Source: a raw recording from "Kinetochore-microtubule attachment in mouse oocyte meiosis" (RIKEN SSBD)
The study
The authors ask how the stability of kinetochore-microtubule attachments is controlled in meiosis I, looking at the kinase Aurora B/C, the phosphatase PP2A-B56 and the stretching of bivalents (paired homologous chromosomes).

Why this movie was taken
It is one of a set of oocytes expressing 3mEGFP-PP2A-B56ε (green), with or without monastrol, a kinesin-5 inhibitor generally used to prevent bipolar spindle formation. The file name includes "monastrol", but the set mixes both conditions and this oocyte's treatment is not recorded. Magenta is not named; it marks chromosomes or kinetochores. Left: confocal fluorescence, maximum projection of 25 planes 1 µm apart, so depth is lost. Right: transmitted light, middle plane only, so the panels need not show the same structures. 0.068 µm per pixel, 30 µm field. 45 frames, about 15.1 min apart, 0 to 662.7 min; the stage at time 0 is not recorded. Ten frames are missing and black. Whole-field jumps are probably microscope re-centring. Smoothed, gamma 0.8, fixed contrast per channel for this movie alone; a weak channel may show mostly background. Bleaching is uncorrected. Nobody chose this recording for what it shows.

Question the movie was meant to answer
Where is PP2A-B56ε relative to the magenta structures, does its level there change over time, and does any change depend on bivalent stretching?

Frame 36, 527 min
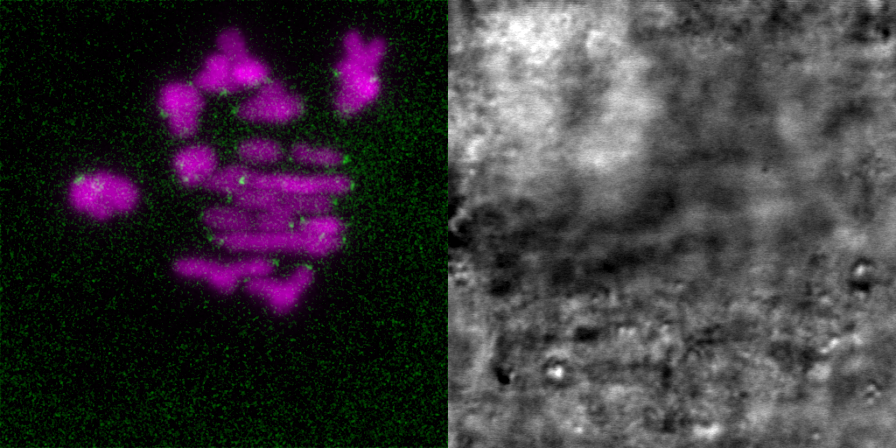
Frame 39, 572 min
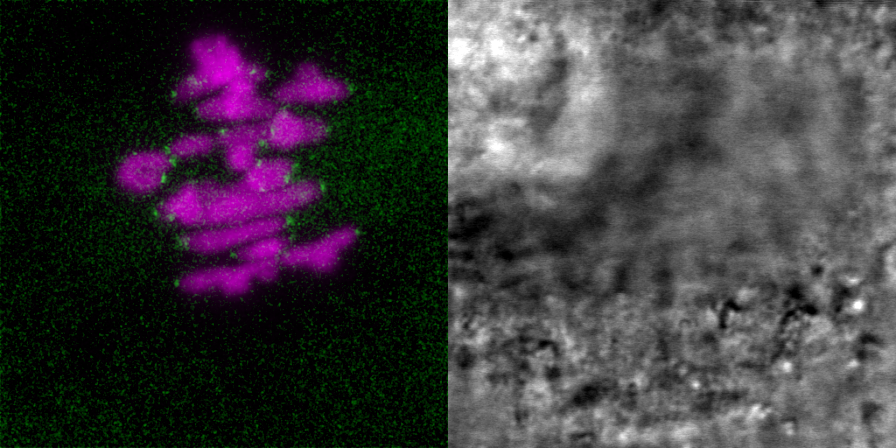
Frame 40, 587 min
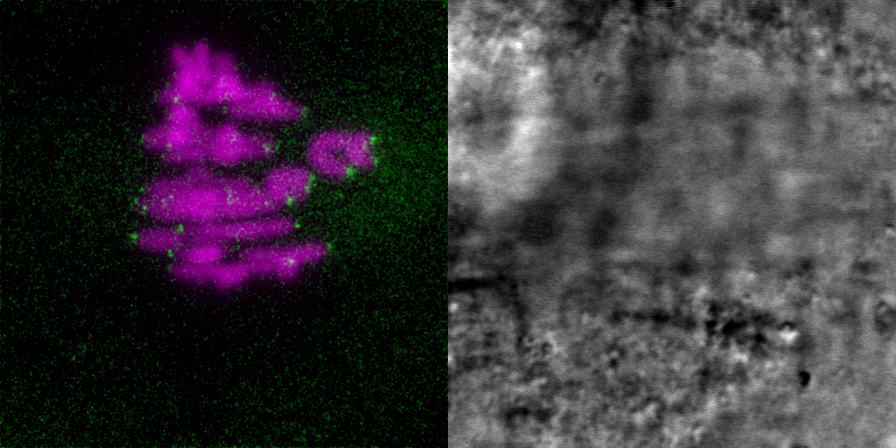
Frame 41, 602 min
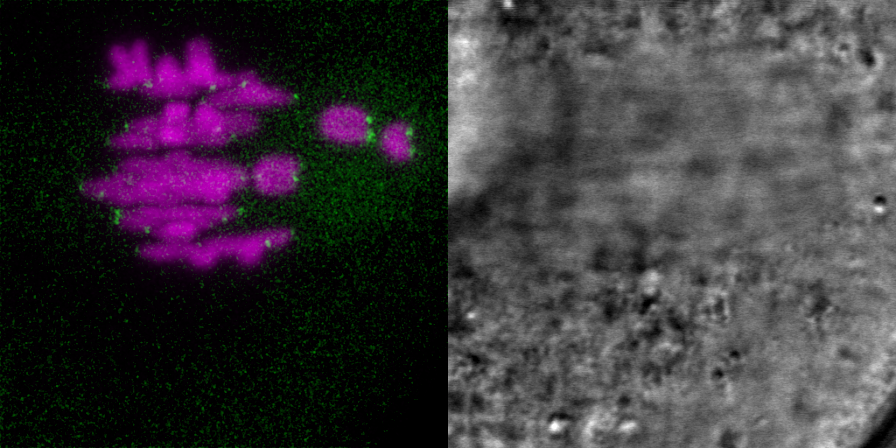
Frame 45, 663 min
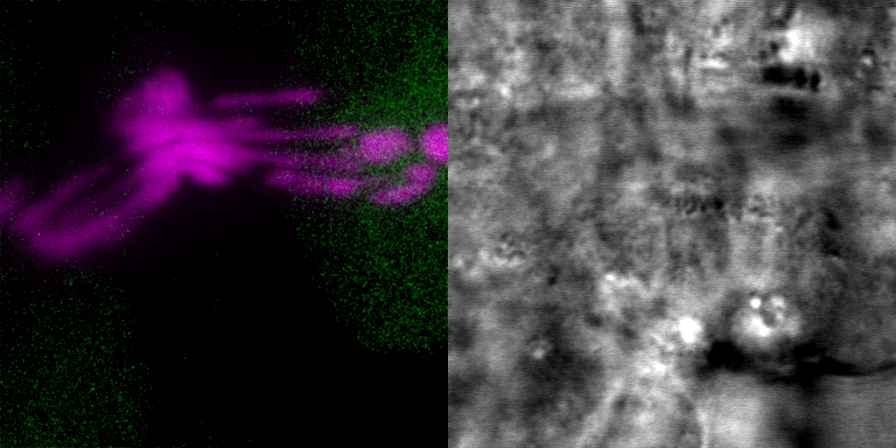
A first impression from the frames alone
Homologues are drawn into long strands through a dense knot instead of separating cleanly. Seen: the plate lengthens along the spindle axis (about 13, 16, then 19 µm in the notes) while most bodies stay continuous rods. By 663 min strands span at least 30 µm and converge on one dense knot, with some rounded bodies at the far end of one side. Established: homologues should part once arm cohesin is cleaved and catenations are resolved. Inference: the anaphase force is present but the link is not released. Incomplete cohesin cleavage, persistent entanglement, or a furrow closing on lagging chromatin would each do this. A contraction of a dying oocyte, light damage or the expressed phosphatase could also contribute.

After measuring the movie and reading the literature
Chromosomes start parting, then jam and stretch
In one of four mouse eggs, the paired chromosomes seem to start parting, but 30 minutes later much of the chromosome material lies in a dense clump with thin strands on both sides, possibly where the cell is pinching in two.

Two tests that would decide this cannot be run: a z-stack, to see whether any strand runs through the knot, and a membrane marker, to see whether a furrow closes on it. The case is one oocyte of four, in one frame, the last.

In normal meiosis I homologues part and move in two groups before the polar body is cut off. L6, from the same set, does this within one 15-min step. The main oocyte does not.

Until about 618 min it has elongated bivalents on a plate and two or three compact bodies off it toward the cortical pole. At 633 min median row length rises from 8.3 to 14.1 µm and bodies face each other in mirror pairs; 6 of 6 detected bands have a central dip, against 2 of 7 one frame earlier. That looks like early anaphase, and corrects the statement that most bodies stay continuous rods. A row-by-row version of the score is less clear: it is also 45-65% in frames 37-41 and falls to 43% in frame 44. At 648 min short bodies are scattered along the axis rather than sorted into two sets.

At 663 min the described picture is real. Magenta spans the 30 µm field and 27% lies within 3 µm of the densest point, against 15-17% before. Strands leave both sides; they are thinner than earlier rods, but modestly (median 0.77 against 0.99-1.50 µm). Some strands show gaps before the knot. Projection could have made the apparent continuity and part of the density; it is unlikely to have made the strands or the 30 µm span.

My best reading is a disordered anaphase whose unsegregated chromatin was gathered and stretched, probably in or near a closing furrow. The cell edge is indented in frames 44 and 45 and green lies in two lobes. Against the furrow: the dark zone between lobes is about 12 µm wide, runs most of the height of the field and overlies cytoplasm-like texture; green loss is regional and clipped; the indentation is about 13 µm from the knot. I therefore put this at 55%, with cause untested.

Unreleased homologues on most bivalents are less likely given frame 43, but partial linkage is open. L8 also forms a dense core with strands after parting into short bodies, so a core does not require unreleased homologues. Damage from long imaging remains possible.

The accessible abstract does not report this; the full paper was not available. The nearest result opened is chromosomes trapped in the furrow of mouse oocytes (PMC6168559); bridges are also known (PMC4319955). What remains new is at most one unexplained example.

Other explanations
1. Homologue link not released on most bivalents (separase/securin failure, uncleaved arm cohesin): about 15%. For: strands on both sides of the knot; blocked proteolysis gives chromosomes trapped in the furrow (PMC6168559). Against: frame 43 gaps and frame 44 short bodies. Release of each pair is not shown, so partial release stays open.
2. DNA entanglement or condensin weakness joining parted homologues: about 12%. For: narrow strands. Against: thinning is modest and stretching alone would do it. Untested.
3. Collapse, contraction or damage of a sick, light-exposed oocyte: about 12%. For: abrupt change in the last frame, wide loss of green around the knot, long imaging, disordered L8. Against: green retained in two lobes, edge indentation already present in frame 44.
4. Projection or movement artefact accounting for the knot or strands: about 6%. Projection can overlay separate chromosomes at different depths and so can make a dense knot and false continuity. It is unlikely to make several 0.7 µm strands or material spanning 30 µm. Rows of repeated marks in transmitted light suggest some movement during scanning, although the sharpness score is unchanged (10.1-10.8).

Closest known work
Nearest: PMC6168559 (opened). Mouse oocytes with Cdk1 inactivated while securin is kept show 'chromosomes trapped within the cleavage furrow'; normal anaphase lasts about 25 min before acute furrowing. Same: mouse meiosis I and, if the inference holds, chromatin at the furrow. Differs: drug-forced with no segregation; here parting seems to begin. What is left as new: at most one unexplained example after apparent partial parting.
PMC4319955 (opened): PLK1 inhibition at the metaphase-anaphase transition gives many lagging chromosomes and bridges and no polar body; 4% of controls had segregation problems with one lagging chromosome. Differs: drug.
PMC8629431 (opened): separase-null oocytes with catalytically dead separase extrude a polar body with unresolved bivalents. Differs: release absent by genetics.
PMC12457643 (opened): KIF11 loss gives poor spindle elongation and delayed or blocked anaphase; passages read do not describe entrapment.
PMC3816256 (opened): Sgol2 loss increases bivalent stretching before anaphase.
PMC3220673 (opened): a single bivalent can keep the checkpoint active.
PMC8280194 (opened): separase is active only about the last 30 min before polar body extrusion.

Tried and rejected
Row dip score as proof of separation: high before anaphase as well. Green loss as a membrane map: regional and clipped, not a neck. Comparing strand FWHM with whole-rod minor axis: dropped for a matched width measure, which shows only modest thinning. Segmentation for counting bodies: plate bodies merge. Transmitted-light sharpness as a motion or death test: no change, uninformative. Assigning monastrol or control by behaviour: not secure. Following single bodies from frame 44 to 45: 15 min and re-centring prevent it.

